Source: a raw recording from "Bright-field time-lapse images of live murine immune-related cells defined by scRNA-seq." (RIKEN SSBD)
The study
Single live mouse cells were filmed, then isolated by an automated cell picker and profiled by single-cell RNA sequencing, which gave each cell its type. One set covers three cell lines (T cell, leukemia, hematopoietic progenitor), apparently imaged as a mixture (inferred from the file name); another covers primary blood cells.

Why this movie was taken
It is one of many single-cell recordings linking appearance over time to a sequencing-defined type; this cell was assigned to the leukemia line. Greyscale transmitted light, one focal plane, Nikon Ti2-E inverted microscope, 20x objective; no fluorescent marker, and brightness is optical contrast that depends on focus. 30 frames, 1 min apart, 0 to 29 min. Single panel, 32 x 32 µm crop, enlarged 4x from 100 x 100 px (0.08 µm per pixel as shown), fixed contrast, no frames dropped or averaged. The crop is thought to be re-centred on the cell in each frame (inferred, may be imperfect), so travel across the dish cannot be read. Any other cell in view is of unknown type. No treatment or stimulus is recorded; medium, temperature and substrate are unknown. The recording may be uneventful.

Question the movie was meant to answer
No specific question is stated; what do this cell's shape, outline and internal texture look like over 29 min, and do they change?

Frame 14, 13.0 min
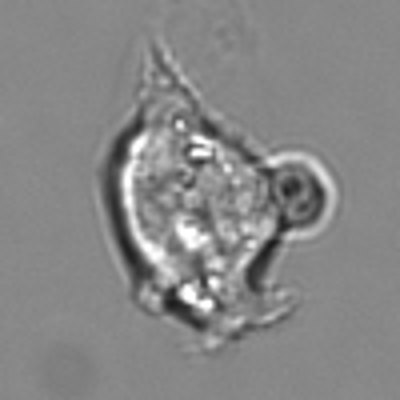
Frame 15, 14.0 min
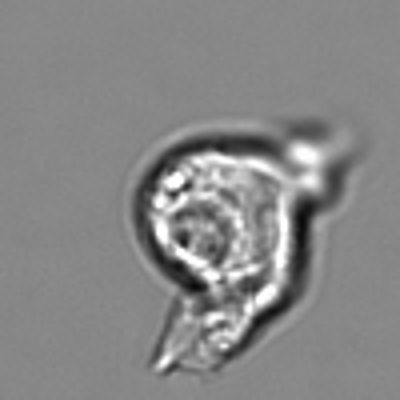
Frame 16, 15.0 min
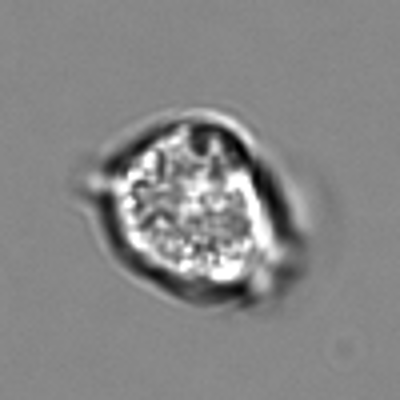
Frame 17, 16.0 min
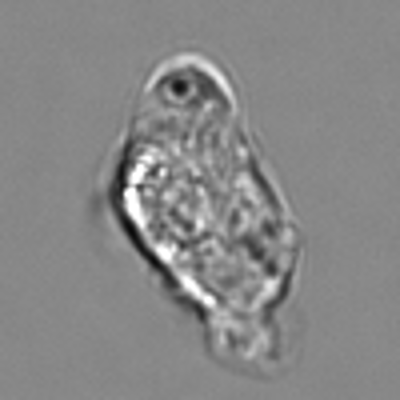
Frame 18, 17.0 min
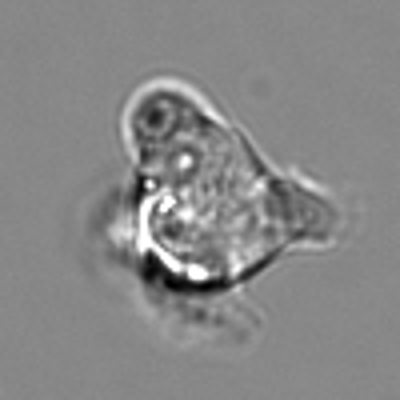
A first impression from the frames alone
Rear identity seems to survive near-complete rounding: front choice resets but the tail does not. Seen: at 13 min the lobe is a pinched knob. By 15 min the cell is a nearly limbless thick oval with a dark body against one rim. At 16 min a smooth, inclusion-tipped lobe stands close to that rim site while a new front forms opposite and travel resumes at about a right angle to the first run. Known: leukocyte uropods are enriched in RhoA/myosin/ERM activity. Inference: a rear-based polarity memory outlasts the visible front, so turns are new front choices made around a kept rear. The lobe is not traceable at 14-15 min, so chance re-formation beside a similar dark body remains possible.

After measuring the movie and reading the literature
Leukemia cell's tail seen before and after rounding
One crawling mouse leukemia cell shows a dark-spotted tail, looks nearly limbless about two minutes later and then shows a similar tail again, but the tail cannot be followed through the gap, and in the picture it comes back about a quarter turn away while the leading side stays roughly put.

The test that matters, following the tail through rounding, cannot be made in this movie, and the directional part of the claim came out against it.

This leukemia cell keeps much the same anatomy for most of the half hour: ruffling protrusions and one smooth finger with a dark body, mostly 2.5-4 um inside the outline. It resembles a uropod, though no marker proves that. The lobe is there at 13 minutes and again at 16-17, and a template built from other frames ranks its spot first at all three times. That template is imperfect: first or second in 13 of 17 clear frames.

Between them the record breaks. At 14 minutes the cell still has a lower process and a defocused upper protrusion. At 15 minutes it is an almost limbless oval (solidity 0.97), but the rim body said to mark the tail is only third of five candidates. It lies 6 degrees from the next lobe; a random lobe would do so against those five 18% of the time, although in other frame pairs unrelated bodies came that close in only 1 of 24. This is weak evidence.

In image coordinates the lobe moves about 89 degrees, while a lower protrusion stays within 42 degrees. That is the reverse of 'tail kept, front reset', unless the whole cell rolled, which cannot be measured. Travel cannot be read from a re-centred crop, and the lobe axis returns to 44-34 degrees by 18-20 minutes, near its earlier direction.

Counting the other movies, there are four such events in three leukemia cells. The lobe returns within 25 degrees in two, both in plate14_44, and about 89 and 170 degrees away in the others. Three further movies have no lasting tail.

The likeliest account is a persistent tail that is contracted, defocused or hidden for a minute or two. In this cell the lobe stays visible while the body rounds at 2 and 7 minutes, and at 7 minutes the spot is missing from a visible lobe, so losing the spot does not mean losing the tail. One focal plane and one-minute sampling could create the disappearance. Rear dissolution with reassembly opposite an existing protrusion remains open. No molecular mechanism was tested.

Durable leukocyte rears are known. In the nearest paper opened, myosin II makes the rear of HL60 cells refractory to new input (PMC8595366); uropod proteins also cluster without a stable uropod (PMC2808253). The record says nothing on this. What remains new is one unproven, unlabelled event, which needs faster imaging with a rear reporter.

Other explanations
1. Rear dissolves and a new tail forms opposite the retained lower protrusion, with the body carried to it (front-led). For: lower protrusion within 42 deg while the lobe moves 89 deg; lobe about 170 deg away after rounding in plate14_40. Against: similar lobe and spot directly before and after; no continuous record of dissolution. About 23%.
2. True rear memory: a cortical patch stays specified after the lobe is lost and seeds the new tail. For: rim body 6 deg from the next lobe; plate14_44, 2 gaps in one cell. Against: rim body only third of five, chance 18%; 89 deg image shift; plate14_40; loss of the lobe itself not shown. About 10%.
3. Chance: another dark body beside an unrelated protrusion. For: five rim candidates, other spots scoring as high. Against: lobe and spot recur together in most of the movie; unrelated bodies come this close in only 1 of 24 other pairs. About 12%.
Imaging: single-plane focus and 1-min sampling could by themselves produce the apparent vanishing (part of the best explanation). No splice, repeat or illumination jump seen: background median 134-138, SD 1.3-1.6. Pixels reach 255 in the bright cell body, degrading texture. Re-centring removes travel but does not rotate the cell; clipping at the crop edge shifts centroids in some frames, not in frames 14, 16, 17.

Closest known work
PMC8595366 (opened), nearest opened: in HL60 neutrophil-like cells an established rear is refractory to new receptor input through RhoA/ROCK/myosin II; polarised neutrophils often steer the old front in a U-turn, and some cells revert to their original polarity. Same: durable rear biases reorientation. Differs: optogenetic stimulus, channels, biosensors, no spontaneous rounding. Left as new: only the unproven case of a spontaneous rounding in one unlabelled leukemia cell.
PMC4747767 (tried, not in the open collection; known only from its title and from PMC8595366 and PMC10553818): directional memory through removal and return of chemoattractant, in part linked to moesin. Differs: stimulus-driven.
PMC2808253 (opened): nocodazole-treated T cells lack a stable uropod, yet uropod receptors and ERM proteins still cluster. Differs: drug and markers.
PMC13503823 (opened): endo-lysosomes accumulate at the T-cell uropod, consistent with a vesicle-bearing rear; no rounding test in passages read.
PMC2276041 (opened): T-cell polarity review; uropod about 3-5 um long, up to 3 um wide; no rounding memory in passages read.
PMC10553818 (opened): guidance in HL-60 cells; cites directional memory.

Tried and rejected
Template search for the inclusion at 14-15 min: no unique hit; at 14 min candidates at 186, 29, 18 and -127 deg. The template is only moderately specific: 13 of 17 clear frames first or second, 4 of 17 fourth to sixth, and NCC above 0.7 in 1-7 of 30 frames of every other movie. My first chance estimate, 10-17% from three spots, was too low; a check finds five candidates and gives 18-29%. Raw dark-spot counts (36-70 per frame) too unspecific. Travel from debris rejected: specks may float and the crop moves. Automated outline peaks at 15 min (165, 357 deg) miss the supposed lobe site at 95 deg.

